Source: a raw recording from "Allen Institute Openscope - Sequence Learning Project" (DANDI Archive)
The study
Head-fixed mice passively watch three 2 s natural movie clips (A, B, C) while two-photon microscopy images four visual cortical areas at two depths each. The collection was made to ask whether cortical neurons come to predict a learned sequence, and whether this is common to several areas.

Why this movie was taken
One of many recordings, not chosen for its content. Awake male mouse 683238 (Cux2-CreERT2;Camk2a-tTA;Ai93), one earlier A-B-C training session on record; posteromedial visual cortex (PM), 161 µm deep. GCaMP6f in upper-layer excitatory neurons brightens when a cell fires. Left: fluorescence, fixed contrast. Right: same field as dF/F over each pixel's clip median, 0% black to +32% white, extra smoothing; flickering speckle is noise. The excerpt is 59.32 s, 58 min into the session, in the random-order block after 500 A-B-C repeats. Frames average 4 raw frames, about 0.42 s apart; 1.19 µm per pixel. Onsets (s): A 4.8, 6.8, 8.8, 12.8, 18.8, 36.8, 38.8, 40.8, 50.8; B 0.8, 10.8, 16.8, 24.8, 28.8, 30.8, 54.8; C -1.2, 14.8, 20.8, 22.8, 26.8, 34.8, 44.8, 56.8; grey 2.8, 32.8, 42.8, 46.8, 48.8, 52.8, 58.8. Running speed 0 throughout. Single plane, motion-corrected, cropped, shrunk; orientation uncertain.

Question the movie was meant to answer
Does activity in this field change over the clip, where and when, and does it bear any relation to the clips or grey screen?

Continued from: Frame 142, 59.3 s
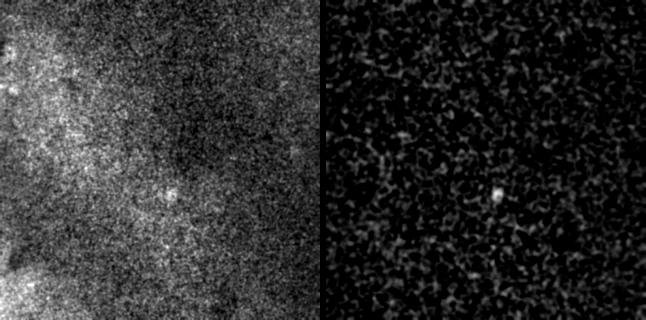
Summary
Upper-layer PM neurons spike, calcium enters, and GCaMP6f brightens until the calcium is cleared. Here that produced sparse, brief events over a mostly quiet field (0.0 s), passing from cell to cell without a population wave; most lasted one to three frames. Each clip recruited its own cells at repeated delays. Early A drove a patch high in the bright band (5.5, 37.4, 41.2, 51.3 s), a soma-sized cell lower in it (7.6, 9.7, 13.5, 37.4, 39.5, 41.6, 51.7 s) and a source across the field. A neuron in the darker tissue fired in all seven B clips, usually peaking 1.2 to 1.5 s in (for example 26.1, 30.3, 56.0 s). A lower source fired 0.3 to 0.8 s into all seven C clips seen from the start, and another cell 1.5 to 1.9 s into the same seven (for example 46.3, 58.5 s). Other neurons burst strongly in grey (4.6, 44.6, 50.5, 53.4 s). Field-wide brightness also followed the clips, but much of it is probably not neural.

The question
Yes: activity changes as local bursts, and part of it is tied to the clips. The mid-B and late-C neurons were active in seven of seven presentations, the early-A cell clearly in seven of nine. Randomly reassigning clip identities rarely or never gave such consistency, even allowing for a search of the whole field. Response strength varied more than timing. The match is not perfect: the B neuron also fired just after a switch from A to C (21.0 s), and the early-C source once in grey (47.5 s). Such serial, time-locked firing is expected: most AM and PM neurons are active in particular movie segments [PMC10619982], and upper-layer V1 neurons respond to movies in sparse, well-timed episodes of variable gain [PMC8397750]. Grey did not silence the field. With one minute of data, full tuning is not established, and expectation is untested.

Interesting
1. Cells divide up a clip: one source fires early in C and another late, and in B a second source (1.6 to 1.9 s) follows the main neuron. Each probably detects a feature shown at that moment. I am confident of the order, less so of the cause. Presenting the clip frames scrambled would separate feature tuning from position in the sequence.

2. Grey-period firing may depend on the preceding clip. The cell beside the bright band fired about 1 s into both grey screens that followed B (3.8, 33.7 s), and the V-shaped cell 0.5 to 0.6 s into both that followed A (43.3, 53.4 s). Delayed offset responses could do this, but the V-shaped cell also burst deep in grey (50.5 s), so my confidence is low. More clip-to-grey transitions would test it.

3. Field-wide brightness rose and fell in a pattern that repeated with each clip and stayed flatter in grey. The rise was nearly equal in bright tissue, dark tissue and vessel shadows, and could begin within about 0.2 s of a change. The animal did not run and the tissue showed no measurable shift. Screen light reaching the detector fits best, with neuropil input perhaps added; I am fairly confident. Recording with the laser off during the clips would decide.

